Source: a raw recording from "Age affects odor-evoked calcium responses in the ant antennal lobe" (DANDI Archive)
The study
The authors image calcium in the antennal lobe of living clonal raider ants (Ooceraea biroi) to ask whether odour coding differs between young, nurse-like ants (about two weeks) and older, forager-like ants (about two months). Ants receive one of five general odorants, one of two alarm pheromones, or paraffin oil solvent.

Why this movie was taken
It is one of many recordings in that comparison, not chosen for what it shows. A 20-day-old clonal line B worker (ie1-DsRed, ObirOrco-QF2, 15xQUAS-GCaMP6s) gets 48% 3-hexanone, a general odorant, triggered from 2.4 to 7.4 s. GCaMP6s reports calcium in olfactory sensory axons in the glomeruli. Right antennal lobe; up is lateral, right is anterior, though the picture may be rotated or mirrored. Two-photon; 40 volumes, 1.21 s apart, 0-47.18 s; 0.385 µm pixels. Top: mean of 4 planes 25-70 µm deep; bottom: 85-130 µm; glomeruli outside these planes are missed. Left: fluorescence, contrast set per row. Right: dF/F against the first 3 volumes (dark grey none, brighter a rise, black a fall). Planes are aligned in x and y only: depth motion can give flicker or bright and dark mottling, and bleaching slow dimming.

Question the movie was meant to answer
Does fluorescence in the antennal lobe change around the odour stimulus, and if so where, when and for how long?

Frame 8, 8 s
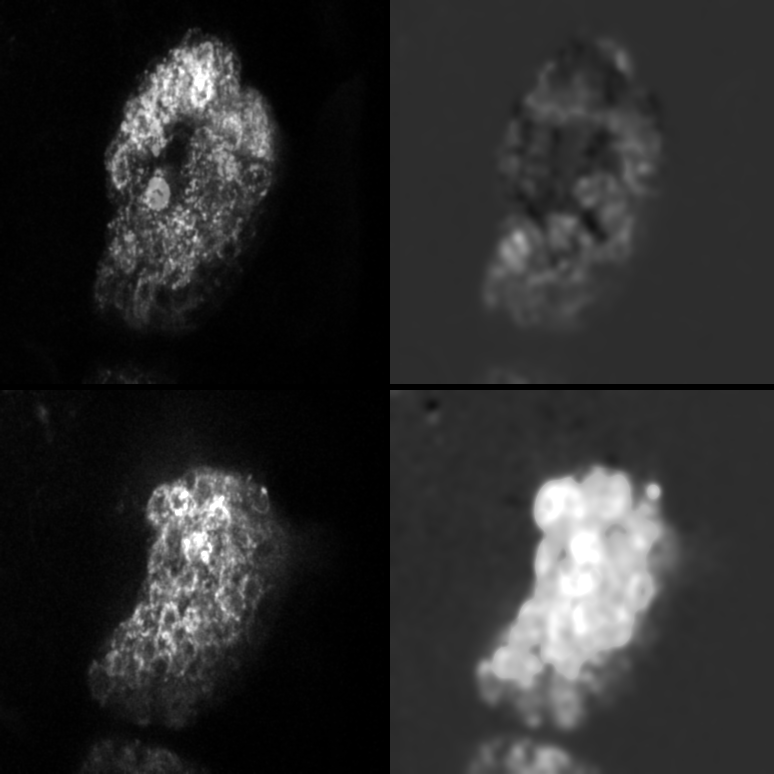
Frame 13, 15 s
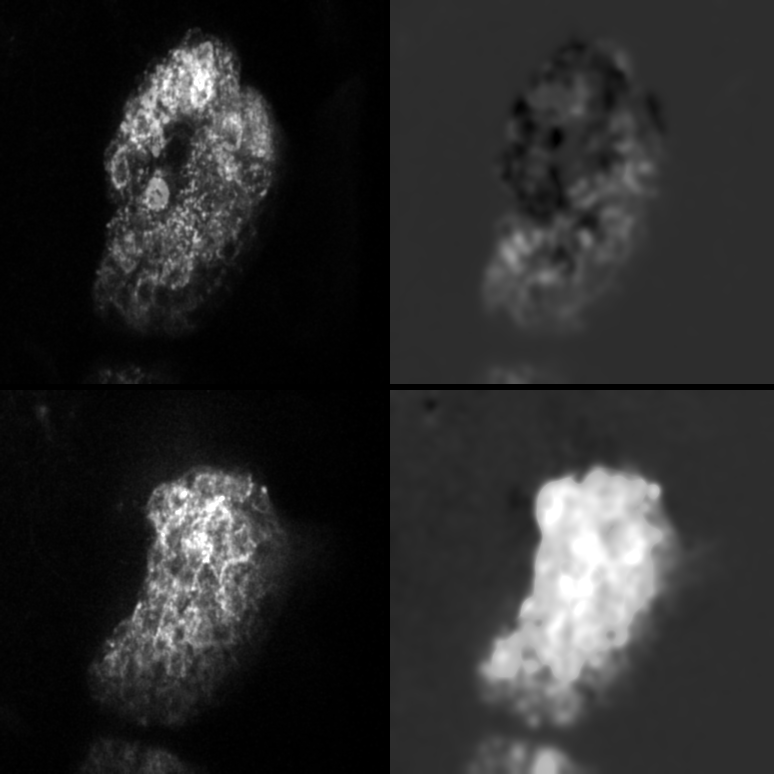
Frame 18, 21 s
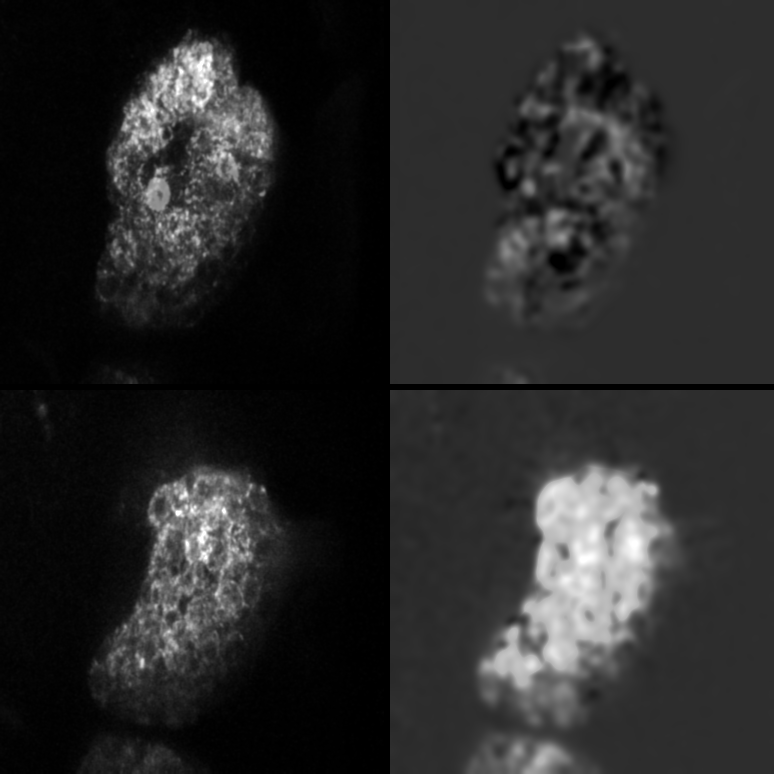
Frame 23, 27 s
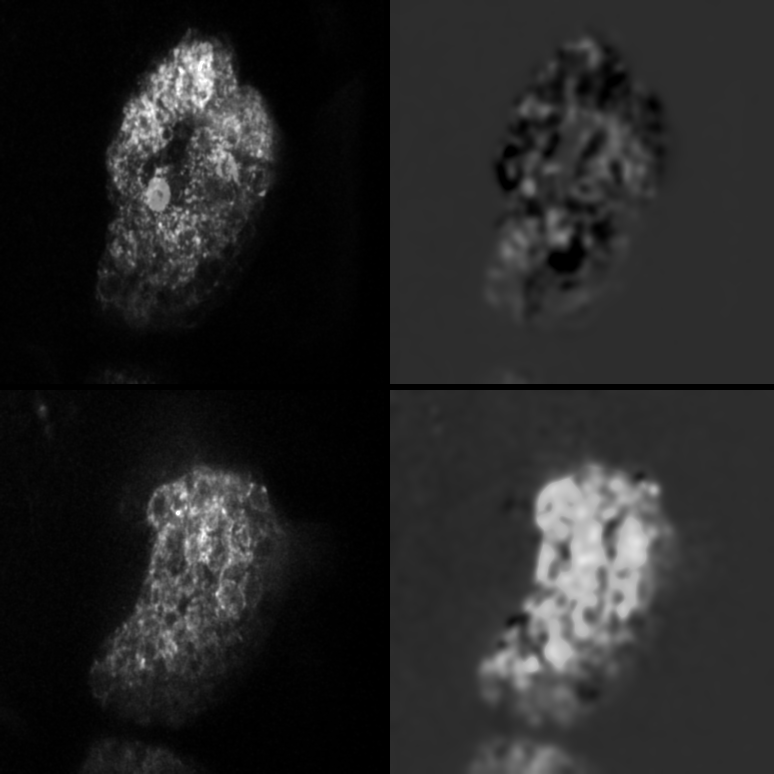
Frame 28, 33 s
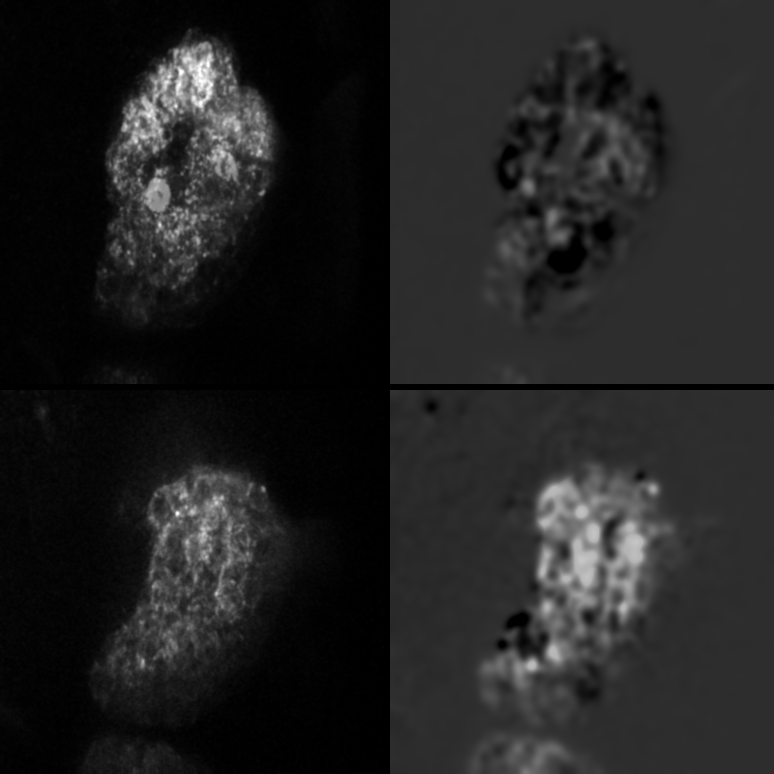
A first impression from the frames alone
Deep sensory-axon calcium outlasts the odour valve by tens of seconds. Seen: the deep rise keeps growing after scheduled offset (7.4 s), peaks near 11 s, is half gone by about 24 s and is still patchy above baseline at 39-45 s. The decline holds between volumes with similar texture, and raw fluorescence follows it. Known: GCaMP6s unbinding takes seconds at most, so the sensor alone is unlikely to set this tail. Inference: lingering ketone, slow receptor deactivation, persistent firing or slow calcium extrusion. The near-common fractional decay noted earlier favours a shared cause, such as vapour persistence, over many independent receptor time courses.

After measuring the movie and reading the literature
Ant smell-nerve signal fades slowly after odour
After a five-second puff of strong 3-hexanone, calcium in the smell-sensing nerve endings of young ants' brains stayed high for tens of seconds in four of four recordings, but whether lingering odour, continued firing or slow calcium clearance causes it could not be tested.

In young clonal raider ants, 3-hexanone raises calcium across the deep sensory axons of the antennal lobe, and in 4 of 4 movies (3 ants) the rise outlasts the valve by tens of seconds. In the main movie it peaks at +178% at 10.9 s, falls to half by 24.2 s and reaches baseline on average near 47 s. At 38.7 s 92% of lobe pixels are above baseline; at 47.2 s 50% are. The first reader's description holds.

The tests that would name a cause (vapour at the antenna, spikes, terminal voltage, solvent and weaker dose) cannot be run on these movies. The cause is therefore untested.

Imaging is an unlikely source. Saturated pixels make no difference to the main half-time, texture is stable, and mostly unresponsive deep tissue in the same ant dims by about 30%, which shortens a tail. Correcting with that curve gives 29.0 s, but the curve is from another trial. Plane averaging could make decay look more uniform than it is.

Neither of 2 alarm-pheromone movies has a lobe-wide tail. Each has one glomerulus that outlasts the valve; at 18-24 s it clears all 300 comparison discs in one movie and only just passes their 97.5% level in the other. I first judged the same-ant glomerulus to decay as slowly as the lobe. Measured alike, it is faster: half at 16.9 against 24.2 s raw, 21.8-23.0 against 29.0 s corrected. That claim is withdrawn.

The reader's interpretation is partly supported. Growth after scheduled offset fits a transit lag in two movies, but in two others calcium climbs until about 16-17 s. Near-uniform decay is compatible with lingering vapour, but also with shared clearance or sensor kinetics. Against one fixed washout, two trials of one ant at one nominal dose differ in half-time, 24.2 and 37.5 s, and almost five-fold in peak; unmeasured dose differences or saturation could explain that.

The paper reports broad 3-hexanone responses in young ants, plots focal glomeruli over time and notes a slower decline in one glomerulus of old ants; I could not see its figures. In flies, strong odour prolongs peripheral responses, and terminal calcium stays high while voltage falls, with lingering odour also left open. What is left as new is a lobe-wide half-time in this species. I judge it a real, repeatable and probably ordinary slow tail.

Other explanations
Dominant cause, by judgement rather than measurement:
(1) Lingering vapour, about 40%. For: near-uniform half-time across deep blocks in the main movie; near-exponential decay; 4 mL vial and manifold, and no photoionisation check or suction in the passage read; in 2 of 4 movies calcium keeps rising to about 16-17 s, as prolonged delivery would give. Against: the two trials of one ant differ. Uniformity is not diagnostic: shared calcium clearance, sensor kinetics and out-of-focus light also give it.
(2) Slow presynaptic calcium clearance plus GCaMP6s, about 30%. For: fly terminals keep high calcium while voltage falls sharply. Against: the faster focal decay in the same ant, and half-times longer than the fly cases read.
(3) Slow receptor deactivation or persistent firing, about 20%. For: prolonged peripheral firing in flies at high dose. Against: nothing here separates it from vapour.
(4) Network, gap-junction or spreading-depolarisation-like event, about 5%. For: in rec_16042183 (1 of 4) superficial planes reach half-rise about 2 s after deep ones, 10.3 against 8.4 s, with mean deep dF/F 8.4, and lobe-wide tails outlast the focal one. Against: no coherent front (plane-fit R2 0.05 or less in that movie) and barely any superficial response in the main movie.
(5) Bleaching, depth motion, averaging or display, under 2% for the tail's existence, more for its exact length.

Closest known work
Nearest: PMC4994068 (opened, passages): Drosophila sensory neurons at high odour intensity, with prolonged peripheral responses and dramatically sustained terminal GCaMP6f calcium despite sharp terminal voltage; the authors leave lingering odour versus intracellular cascades open. Differs: 1 s pulses, one receptor, shorter tails. PMC11265976 (opened, passages): the same recordings; broad 3-hexanone response and a slower PGb decline in old ants; no lobe-wide decay in the passages read. PMC5960692 (opened, passages): Drosophila Orco axons, a median 27% 'prolonged' responses with near-rectangular odour pulses; most return to baseline within the 20 s recorded. PMC6581506 (opened, passages): terminal calcium sustained during stimulation while firing adapts; not a post-odour tail. PMC2841603 (opened, passages): another ant, projection neurons, return over several seconds after 1 s odours. PMC13733831 (opened, abstract): spontaneous activity in pupae of the same species; not odour-evoked. PMC11449909, PMC5524537 (not opened): offset coding and receptor neuron kinetics. PMC10334690, an id from memory for the earlier ant imaging paper, was not in the collection. Left as new: only a lobe-wide half-time in this species, 4 of 4 movies, with the cause unknown.

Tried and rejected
Processing: movies average 4 planes, align each in x and y, smooth lightly and set display contrast per movie. Averaging can blend glomeruli and make decay look uniform; depth motion can mottle; neither gives a smooth lobe-wide rise to +178% that returns over 35 s. Texture correlation between successive main volumes is at least 0.88. Saturation: excluding saturated pixels moves half-times by at most 1.2 s. All 40 volumes are used, so no excerpting, but the clip ends at 47 s, before rec_16042183 returns to baseline. Only 8 of 33 planes are seen.
Bleaching shortens rather than makes the tail, but tail length depends on the correction: 24.2 s raw, 29.0 s corrected.
My claim of equal focal and lobe-wide tails: withdrawn after the like-for-like test.
Transit delay as the reason for growth after offset: fits 2 of 4 movies only.
Travelling wave: plane-fit R2 0.08 or less in main deep, rec_16042183 and rec_16044295; 0.53 in rec_16045087 deep, which has depth jumps (lowest successive correlation 0.37), and 0.31 in main superficial on few pixels.
Larger response, longer tail: r=0.09 across main blocks, though the largest trial is the slowest, and r=0.76 in rec_16044295 superficial.
Volatility: the 4-methyl-3-heptanol glomerulus falls to half at 37.5-39.9 s (42 s), but in one older ant with early motion, so no trend is claimed.

